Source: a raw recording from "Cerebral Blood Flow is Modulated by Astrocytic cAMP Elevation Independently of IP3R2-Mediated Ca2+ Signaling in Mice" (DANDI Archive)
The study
The authors ask whether raising cAMP in mouse cortical astrocytes, which wrap the brain's blood vessels, changes vessel diameter, and whether this needs calcium release through IP3 receptor type 2 (IP3R2). AAV delivers bPAC, a bacterial enzyme that makes cAMP under blue light, to astrocytes.

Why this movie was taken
It is one of many recordings comparing IP3R2 wild-type and knockout mice given the same light pulse. This is a wild-type female, 15 weeks, awake; somatosensory cortex is seen from above with a one-photon macroscope. Albumin-mScarlet labels blood plasma, so surface vessels are bright; astrocytes, cAMP and calcium are not shown. Left: fluorescence. Right: smoothed change from the first 14 s (grey none, white brighter, black dimmer; -5% to +5%). Bright lines along both walls mean widening, dark lines narrowing, one of each movement. Blue light: 14.2-15.2 s; its leak into the camera may dim all vessels then. The clip is an excerpt, 0-89.4 s, 150 frames about 0.6 s apart, each averaging three raw frames. Sideways shifts were corrected and broad brightness changes divided out. Slow, even vessel brightening can come from background bleaching. Scale not recorded.

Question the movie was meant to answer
Do surface vessels change diameter after the blue-light pulse in this wild-type mouse and, if so, which vessels, in which direction and when?

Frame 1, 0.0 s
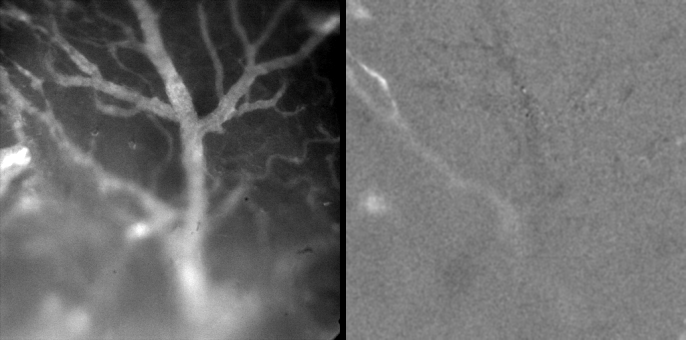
Pial vessels on the surface of this mouse's somatosensory cortex carry blood over the tissue that astrocytes and neurons occupy, and albumin-mScarlet in the plasma outlines their lumens. The broad trunk with converging branches is probably a vein collecting from tributaries, and the thin winding vessels beside it may be arterioles, though shape alone cannot settle this. Arterioles have contractile smooth muscle that sets their calibre, while veins mostly change passively. Astrocyte endfeet wrap vessels that enter the cortex, and astrocytes can influence tone through released signals and ions. The experiment will use bPAC to raise astrocytic cAMP with one second of blue light and ask whether vessels respond while IP3R2 calcium release is intact.

No light has been given yet, so this is baseline. Most of the network sits close to its 14-s average, but one vessel running obliquely toward the trunk is brighter than its own average, most strongly in a thin upstream segment. It may hold more plasma or be slightly wider at this moment, as in the spontaneous vasomotion known in awake mice. The signal is a single streak rather than a clear pair of wall lines, so a change in plasma content, focus or position remains possible. Any light response must exceed this resting variability.

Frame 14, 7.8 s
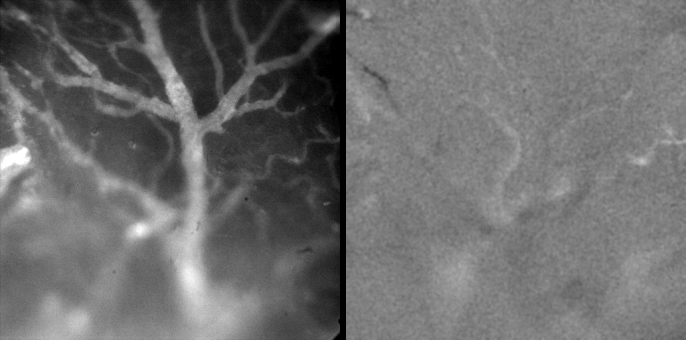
No light has been delivered, so these changes are spontaneous and show how variable the vessels are at rest. The oblique vessel goes from brighter than its average to dimmer within about a second. Its thin upstream segment brightens again from 4.2 s, and by 6.6 s the whole vessel is bright past its junction with the trunk, fading by 7.8 s. This order suggests a plasma-rich stretch of blood, with fewer red cells, carried toward the trunk. A streak along the lumen without paired wall lines fits this better than the vasomotion suggested earlier, which is usually slower.

The winding vessel on the far side of the trunk and the thin curved vessel beside it swing together instead: both are dark at 4.2-4.8 s and bright at 7.8 s. If these are arterioles, they may be narrowing and then dilating slightly, as in vasomotion or with arousal. Blurred bands in the out-of-focus tissue swing the same way, perhaps deeper parts of the same tree, while the trunk does not follow. However, bright and dark bands lie side by side near the trunk at 7.8 s, so a small brain movement or focus shift may contribute.

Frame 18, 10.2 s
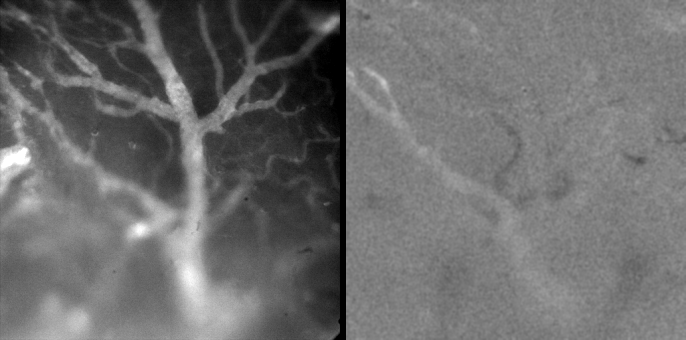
No light has been given yet, and the resting fluctuations continue. The oblique vessel is darker than its average along its length at 9.0 s. By 9.6 s it is mostly back to average except near the junction, where it stays dark, and at 10.2 s it is bright from its upstream fork into the trunk beyond the junction. The upstream end recovering before the junction supports blood of varying plasma content flowing toward the trunk, which fits a draining vein. The lumen brightens as a whole, without paired wall lines, so this is not evidence of widening.

The curved vessel and the winding vessel do the opposite: brighter at 7.8-8.4 s, near average, then darker at 10.2 s. They may belong to one arteriolar tree narrowing slightly after a brief dilation, since a vessel this thin could show calibre change as a single line. The blurred patches around them reverse too, so a focus shift remains possible.

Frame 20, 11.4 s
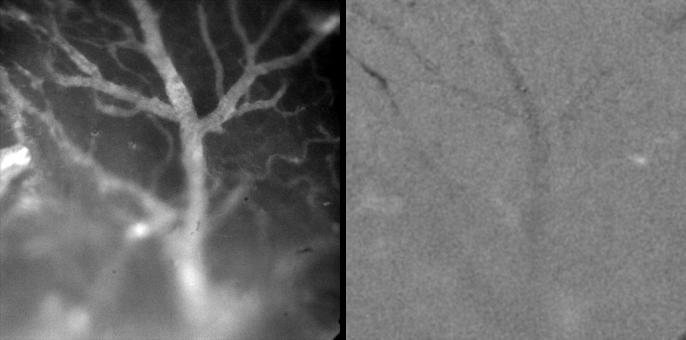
The oblique vessel finishes passing its plasma-rich blood into the trunk, still at rest, with no light given. At 10.8 s the thin limb of its upstream fork has turned dark while the other limb and the shared vessel stay bright. By 11.4 s the dark stretch reaches the fork, and the shared vessel is back near average, with only a faint bright remnant by the junction. The two limbs probably deliver blood with different plasma and red-cell content, and the upstream-first clearing again supports drainage toward the trunk, as in a vein.

The trunk and several of its other tributaries become faintly darker at 11.4 s, perhaps because slightly more red cells displace labelled plasma; no paired wall lines indicate narrowing. The curved vessel returns to average within about 1.2 s, the winding vessel shows a short bright stretch at 11.4 s, and the blurred dark patches fade too. The recovery is shared by the possible arterioles and the blurred patches but not by the trunk, which darkens. That fits vasomotion in one connected arteriolar tree rather better than a whole-field movement or focus shift, although neither is excluded.

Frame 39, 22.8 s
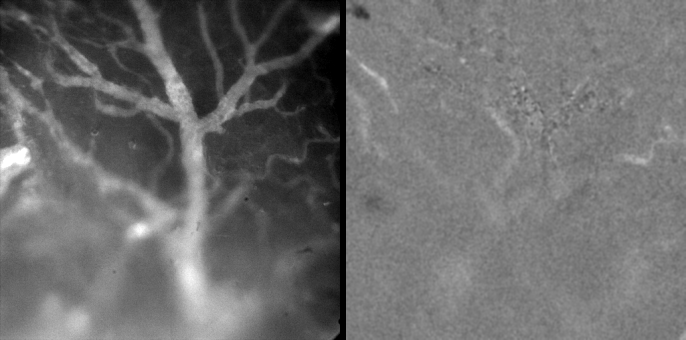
The possible arterioles brighten around the bPAC pulse, but the change begins before the light and does not last, so it cannot be a response to cAMP from the start. The winding vessel is already bright at 13.2 s, most strongly so at 15.0-15.6 s, and back near or below average by 16.2-16.8 s, when the curved vessel is slightly dark. The curved vessel brightens more weakly over the same seconds. Both brighten together again at 22.8 s. The lines are single rather than paired, and similar swings occurred at rest, so continued vasomotion is likely. Light leak would dim vessels, so it did not cause the brightening. A thin vessel among the trunk's upper tributaries also brightens faintly at 12.0-13.8 s, before the light, then largely fades.

The oblique vessel is dark along its length from 12.0 s, so a red-cell-rich, plasma-poor stretch of blood probably began arriving independently of cAMP. It is darkest near 15 s, when light leak may add to the dimming, and has nearly cleared by 19.2 s. One upstream limb then brightens, continuing the resting pattern. The trunk shows no continuous wall lines; the speckle around its fork probably reflects a small shift.

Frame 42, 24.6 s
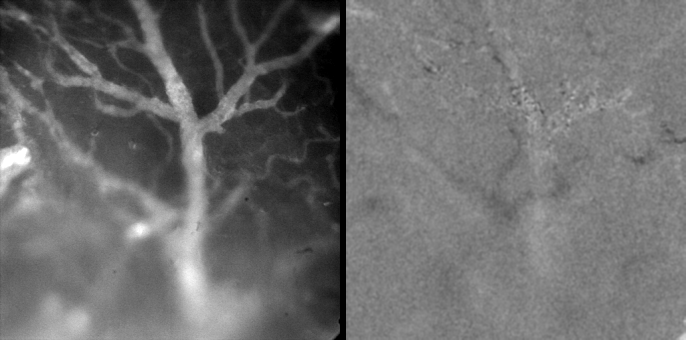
The possible arterioles do not hold the brightening seen at 22.8 s, so this is not a sustained dilation after the bPAC pulse. The winding vessel fades by 23.4 s and has short dark stretches by 24.0-24.6 s. The curved vessel fades more slowly and is faintly dark at 24.6 s, together with a blurred dark band on both sides of the trunk. Their shared reversal suggests a connected arteriolar tree crossing the trunk and narrowing slightly, perhaps as part of the resting vasomotion known in awake mice. A focus shift or brain movement could do the same, as it may have before the light.

The trunk becomes faintly brighter below its fork, across the lumen and without paired wall lines. Its blood may carry more plasma, but widening is not shown, and slow bleaching could contribute. The oblique vessel's upstream limb brightens to 23.4 s and then clears, another passing plasma-rich stretch like those at rest.

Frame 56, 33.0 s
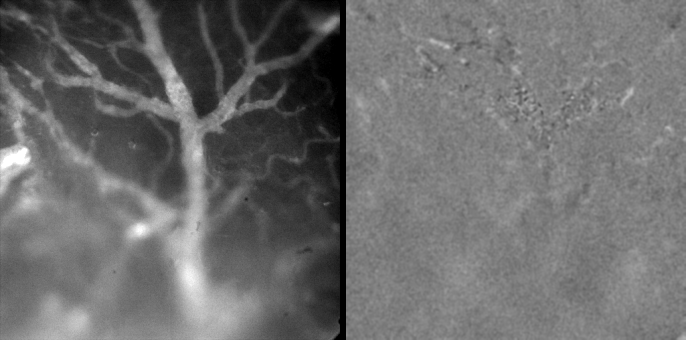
By 33.0 s, 17.8 s after the light ended, the larger surface vessels still show no sustained diameter change. The main variation is again in the blood that the oblique vessel drains. One upstream limb is mostly bright from 25.8 to 31.8 s, but the shared vessel is clearly bright past the junction only at 25.8-26.4 s and 31.2-31.8 s, when the second limb is also brighter. At 27.6 and 30.0 s the shared vessel is faint, probably because plasma-poorer blood from the second limb dilutes the mixture. All of it is near average by 33.0 s, without paired wall lines.

The possible arterioles recover from their darkening: the curved vessel is faintly bright at 27.6 s and again at 33.0 s, when the winding vessel brightens in short stretches too. This fits small resting vasomotion, and is no stronger than before the light. The thin vessel among the trunk's upper tributaries, faintly bright before the pulse, is bright again at 26.4-27.0 s and stays visible as a short line to 33.0 s. It may be slightly wider or hold more plasma. The trunk's brightening at 24.6 s is gone by 25.8 s, so slow bleaching did not cause it; passing plasma or a brief focus change fits better.

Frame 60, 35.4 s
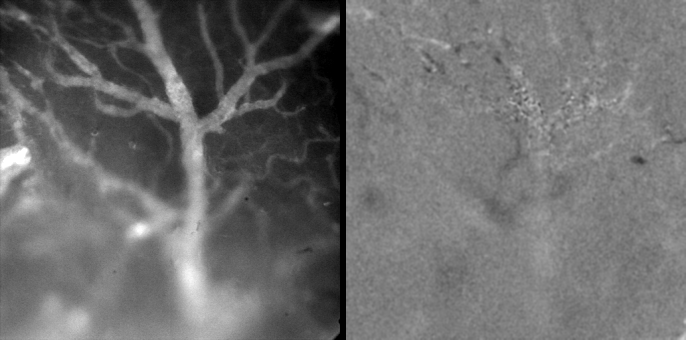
The possible arterioles dim again, about 20 s after the bPAC pulse ended, in a short swing resembling the one at 22.8-24.6 s. The curved vessel, faintly bright at 33.6 s, is a thin dark line by 34.8 s and darker at 35.4 s, and a faint dark stretch appears across the trunk. The winding vessel is dark in short stretches, but partly bright nearer the trunk. A similar bright-to-dark swing occurred before the light, so this fits recurring vasomotion, perhaps slight narrowing, rather than a cAMP response. The trunk again brightens below its fork without paired wall lines, so a repeated focus shift or brain movement could also explain the pattern.

The oblique vessel meanwhile carries another probably plasma-poor stretch: it is dark along its length at 33.6 s, then clears upstream first. The dark patch persisting by the junction may be slower-clearing blood or an overlapping arteriole. No sustained diameter change has appeared.

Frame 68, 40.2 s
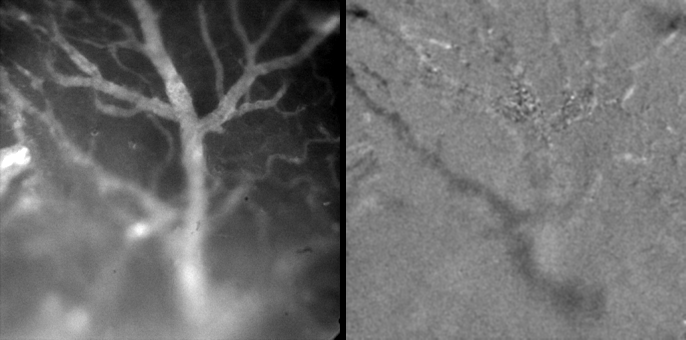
The oblique vessel probably drains another plasma-poor, red-cell-rich stretch of blood, now 22-25 s after the light. It darkens faintly along its length at 37.2 s, and by 37.8-38.4 s the dark band continues past the junction. It weakens slightly upstream at 39.6 s, then is strongest at 40.2 s. Beyond the junction the band keeps to the near side of the trunk before crossing toward its far side downstream, while the neighbouring lumen brightens slightly. Venous streams often run side by side before mixing, so this supports inflow from the oblique vessel, although a vessel passing beneath the trunk is still possible. The dark signal fills a lumen rather than lining both walls, so narrowing is not shown.

The possible arterioles stop dimming by 36.0 s. The curved vessel is faintly bright at 40.2 s, as are short stretches of the winding vessel, but bright and dark edges on upper branches suggest brain movement. No sustained diameter response is visible.

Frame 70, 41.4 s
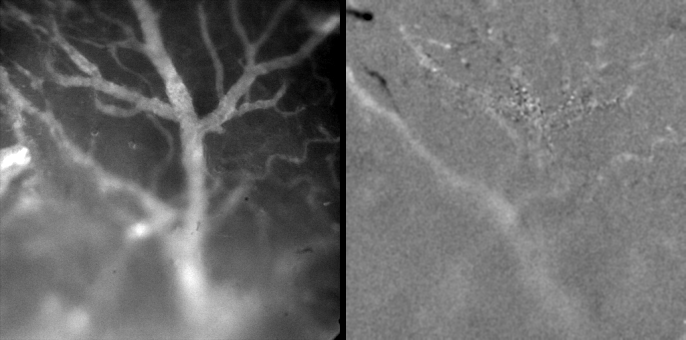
The oblique vessel probably clears its plasma-poor blood and fills with a plasma-rich stretch within 1.2 s, now 26 s after the light. At 40.8 s the shared vessel is near average upstream but still dark at the junction and beyond. By 41.4 s it is bright through the junction and faintly along the trunk's path, again upstream first, supporting drainage toward the trunk. A short part of one upstream limb is dark while the other is bright, so the limbs probably still carry different blood. Bright signal fills the lumen without paired wall lines, and this speed fits passing blood better than a calibre change.

The curved and winding vessels are bright together at 40.2-40.8 s, and a faint bright path from the junction across the trunk links them. They are probably one arteriolar tree crossing the trunk, dilating slightly as a unit. The curved vessel is already weaker by 41.4 s while the winding vessel still shows a faint, continuous line, so this looks like another brief swing rather than a lasting response.

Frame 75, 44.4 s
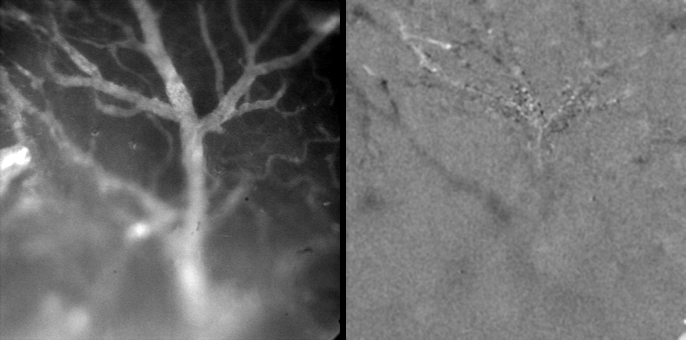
The oblique vessel probably replaces its plasma-rich blood with plasma-poor, red-cell-rich blood, 27-29 s after the light. Its bright signal weakens from 42.0 s, is almost gone by 43.8 s, and the shared vessel is dark to the junction at 44.4 s. One upstream limb is already dark by 42.6 s while the other still feeds bright blood. The vessel dims once this second limb loses its signal, so its content probably follows the mixture from both. A small dark patch by the junction appears at 42.6 s, before the upstream vessel darkens. The arteriole-like path linking the curved and winding vessels passes there, and both of those vessels are dim at that moment, so the patch probably belongs to that path rather than to the draining blood. The oblique signal fills the lumen without paired wall lines, so narrowing is not shown.

The winding vessel's brightening fades by 42.0 s and turns dark at 42.6 s, with short dark stretches again at 44.4 s, so it was not a sustained dilation. Bright lines beside dark ones along the trunk's upper tributaries suggest slight brain movement rather than calibre change.

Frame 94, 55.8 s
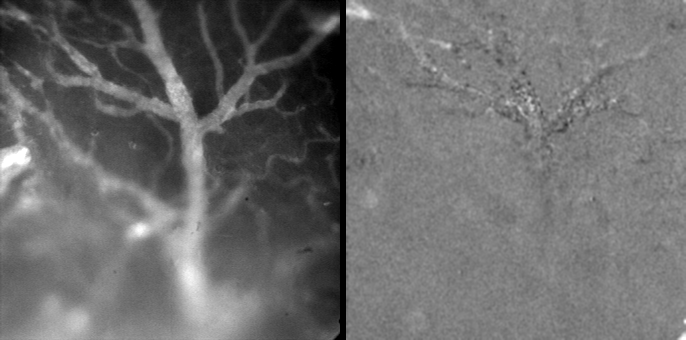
The oblique vessel probably drains two more plasma-poor, red-cell-rich stretches of blood, 29-41 s after the light, with no sign of a calibre change. At 46.2 s both upstream limbs are dark together, and the shared vessel is dark along its length, past the junction and across toward the trunk's far side downstream. This supports the idea that its content follows the mixture from both limbs. By 48.0 s the limbs and upstream part have cleared while the junction stays dark, again upstream first as in drainage toward the trunk. One limb is bright at 50.4-52.2 s, then both darken more weakly at 54.0 s, leaving only a faint trace by the junction at 55.8 s.

The possible arterioles are quieter for several seconds, then brighten slightly at 53.4 s and dim at 54.6 s, a weak swing like those at rest; no delayed dilation or narrowing lasts. The thin vessel among the trunk's upper tributaries stays brighter than its baseline throughout. At 55.8 s one upper tributary of the trunk has a bright edge opposite a dark one, which fits slight sideways brain movement rather than widening.

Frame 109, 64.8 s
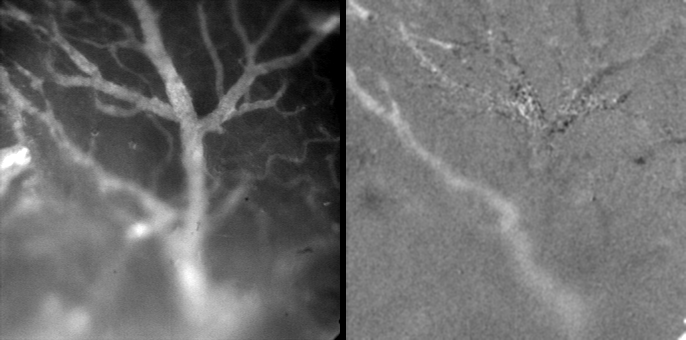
The oblique vessel probably fills with plasma-rich, red-cell-poor blood from both upstream limbs, 48-50 s after the light. It stays near its average until 60.0 s. The thinner limb brightens first, at 61.8 s, while the shared vessel barely changes, so this limb alone probably supplies too little blood to shift the mixture. At 63.6 s the larger limb is bright and the signal fades along the shared vessel toward the junction. By 64.2-64.8 s both limbs and the whole vessel are bright past the junction and toward the trunk's far side downstream. This again supports drainage in that direction and mixing from two limbs. The band beyond the junction could be a separate stream within the trunk or a vessel crossing beneath it.

Signal fills the lumen without paired wall lines, so a late dilation is not shown. The possible arterioles make another small swing, slightly bright at 60.6 s and dim at 61.8 s, and the winding vessel has a short dark stretch at 64.2-64.8 s; neither holds a calibre change.

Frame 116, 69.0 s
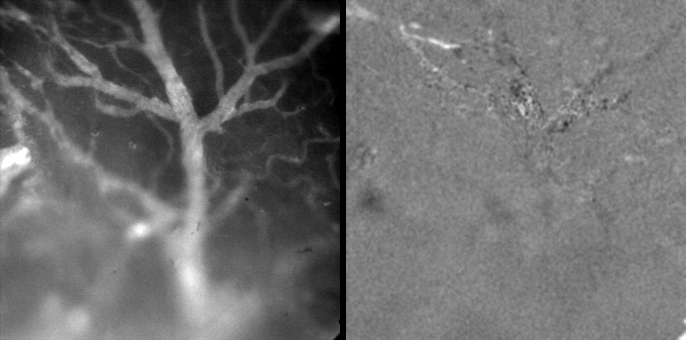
A thin vessel among the trunk's upper tributaries brightens clearly, 50-52 s after the light, and holds the new level. Its signal rises from about 1% above baseline at 65.4 s to about 2% by 67.2 s. The line stays in place, and its neighbours do not sharpen, so movement or focus explains it poorly. It may be widening or filling with more plasma; a single line in so thin a vessel cannot tell these apart.

The oblique vessel meanwhile probably clears its plasma-rich blood while its thinner limb delivers alternating plasma-poor and plasma-rich stretches. That limb turns dark from 65.4 s, yet the shared vessel stays bright through 66.0 s and fades only once the larger limb does, by 67.2 s. The larger limb therefore probably sets most of the mixture. At 67.8 s the thinner limb is bright upstream but still dark near the fork, and by 68.4 s the bright stretch reaches the fork. This is direct support for flow toward the shared vessel, and such a moving boundary fits passing blood far better than a calibre change. Both limbs and the shared vessel are near average at 69.0 s. The curved and winding vessels show no sustained change.

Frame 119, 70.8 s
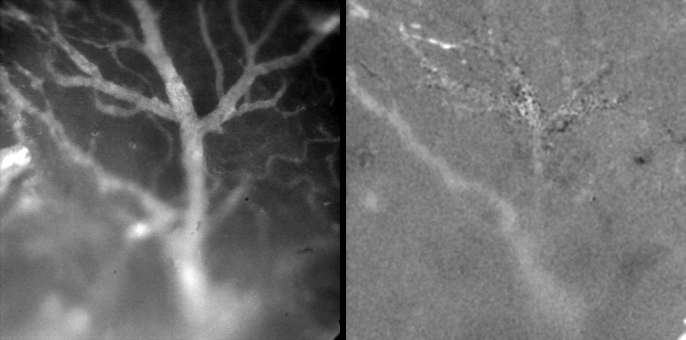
The oblique vessel probably fills with another plasma-rich, red-cell-poor stretch of blood, 54-56 s after the light. It is near average at 69.0 s, and only a faint trace appears at 69.6 s. By 70.2 s both upstream limbs are bright, the thinner one most strongly, and the shared vessel is weakly bright past the junction. At 70.8 s the thinner limb has lost its signal and is partly dark, yet the shared vessel is brighter while the larger limb stays bright. This again suggests the larger limb supplies most of the mixture. The whole length appears within one frame interval, so flow direction is not resolved this time.

The signal fills the lumen and continues toward the trunk's far side without paired wall lines, so widening is not shown. The trunk brightens faintly in a short strip below its fork, which could be plasma content or a slight shift. The winding vessel is bright in a short stretch at 69.0-69.6 s and dark by 70.8 s, when the curved vessel is slightly dim too; this is another brief swing of the possible arterioles, not a late sustained response.

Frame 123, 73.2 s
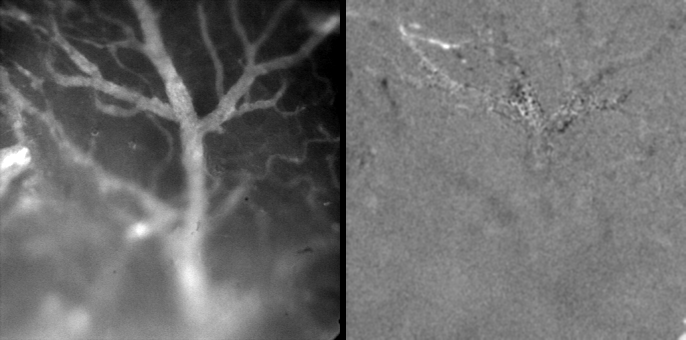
The oblique vessel probably clears its plasma-rich blood, 56-58 s after the light. Its thinner limb turns dark from 71.4 s, most strongly at 72.0 s, while the larger limb and shared vessel stay bright. They then fade together, and by 72.6 s only a faint trace remains at the junction and beyond, so the last signal again lies downstream, as in drainage toward the trunk. A weak dark patch at the junction at 73.2 s may be plasma-poorer blood following.

A short spur beside the junction behaves differently: a small dark patch there at 71.4 s is followed by faint brightening at 72.0-72.6 s, as the main vessel fades. The spur lies along the arteriole-like path that passes the junction, and that tree is still dim at 71.4 s, so the patch may belong to it; a separate tributary with its own blood remains possible.

The trunk's bright strip is gone by 72.0 s, and its upper tributary on the winding vessel's side becomes faintly dark without paired wall lines. The curved and winding vessels show no sustained calibre change, while the thin vessel among the other upper tributaries keeps its raised signal.

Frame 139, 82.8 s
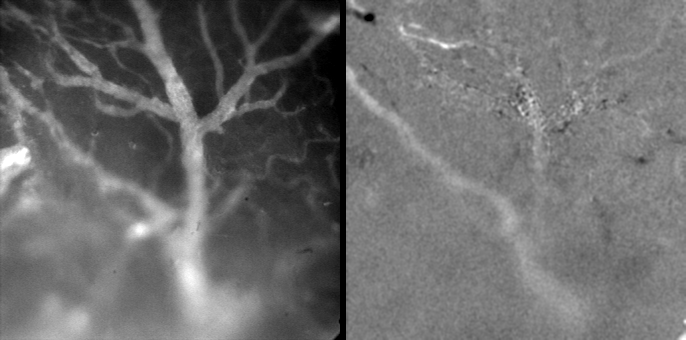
The oblique vessel probably drains three plasma-poor, red-cell-rich stretches and then a plasma-rich one, 60-68 s after the light. It is dark at 75.0 s, most strongly at the junction, then weaker at 76.2 s, dark again at 78.0 s and near average at 79.8 s. By 81.0 s it is dark along its whole length to the trunk's far side, and by 82.8 s that same path is bright, having filled from the larger limb to the junction first at 82.2 s. Smooth muscle rarely reverses calibre this fast, and the signal fills the lumen without paired wall lines, so passing blood still fits best.

The curved vessel brightens at 81.0-81.6 s together with the path across the trunk, the winding vessel and the blurred bands, then all dim at 82.8 s while the trunk and its upper tributary brighten faintly. This is one of the larger swings of the possible arteriolar tree, far too late and brief to stand out from its vasomotion. The thin bright vessel among the upper tributaries persists, so its plasma content or width stays raised. A short thin vessel on the far side of the trunk has become slowly darker, perhaps narrowing or shifting slightly, as bright and dark marks beside it suggest.

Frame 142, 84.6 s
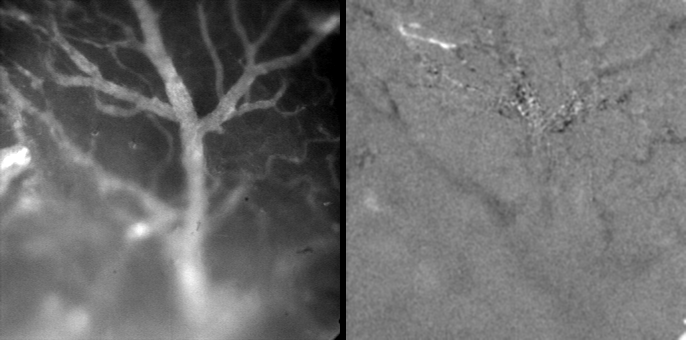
The possible arterioles dim together in the deepest swing so far, 68-69 s after the light, just after they were bright. The curved vessel is a thin dark line at 83.4 s that has mostly faded by 84.6 s, while the winding vessel keeps short dark stretches and the blurred bands darken too. Resting vasomotion, with slight narrowing of one connected tree, fits this quick reversal. The trunk loses its brightening, and its upper tributary turns faintly dark, so a small focus change may contribute; neither was a lasting dilation.

The oblique vessel probably clears its plasma-rich blood and receives plasma-poor, red-cell-rich blood. Its bright signal is much weaker at 83.4 s and lingers mainly at the junction and beyond, so clearing again runs downstream, as in drainage. A V-shaped dark patch forms near the junction at 84.0 s, before the vessel upstream darkens, and continues into the dim curved vessel, so it probably belongs to the arteriole-like path passing there, as at 42.6 s. By 84.6 s the shared vessel itself is dark along its length to the junction, only faintly beyond. No paired wall lines indicate narrowing.

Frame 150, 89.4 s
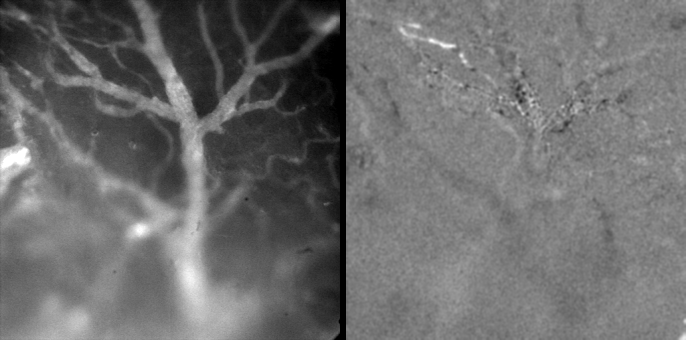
The oblique vessel probably drains one last plasma-poor, red-cell-rich stretch of blood, 70-74 s after the light. It is dark past the junction by 85.2 s and strongest at 86.4-87.6 s, when both limbs are dark. In the thinner limb the darkest stretch starts upstream at 86.4 s and reaches the fork by 87.6 s. At 88.8 s this limb is still dark while the larger limb and shared vessel have largely cleared, again suggesting the larger limb dominates the mixture. Only faint traces remain at 89.4 s.

The curved vessel brightens faintly at 87.6 s and again at 89.4 s, and the winding vessel's dark stretches fade, so the possible arterioles are still swinging as they did at rest. The thin bright vessel among the upper tributaries gains a segment toward the trunk from 87.0 s.

Over the whole excerpt, neither the trunk and its larger tributaries nor the curved and winding vessels show a clear, sustained diameter change after the bPAC pulse. The thin upper vessel is the exception: its signal has risen to about 2.3% above baseline and stayed up. It first brightened before the light, and extra plasma could explain it as well as slight dilation, so it is weak evidence for a cAMP response.

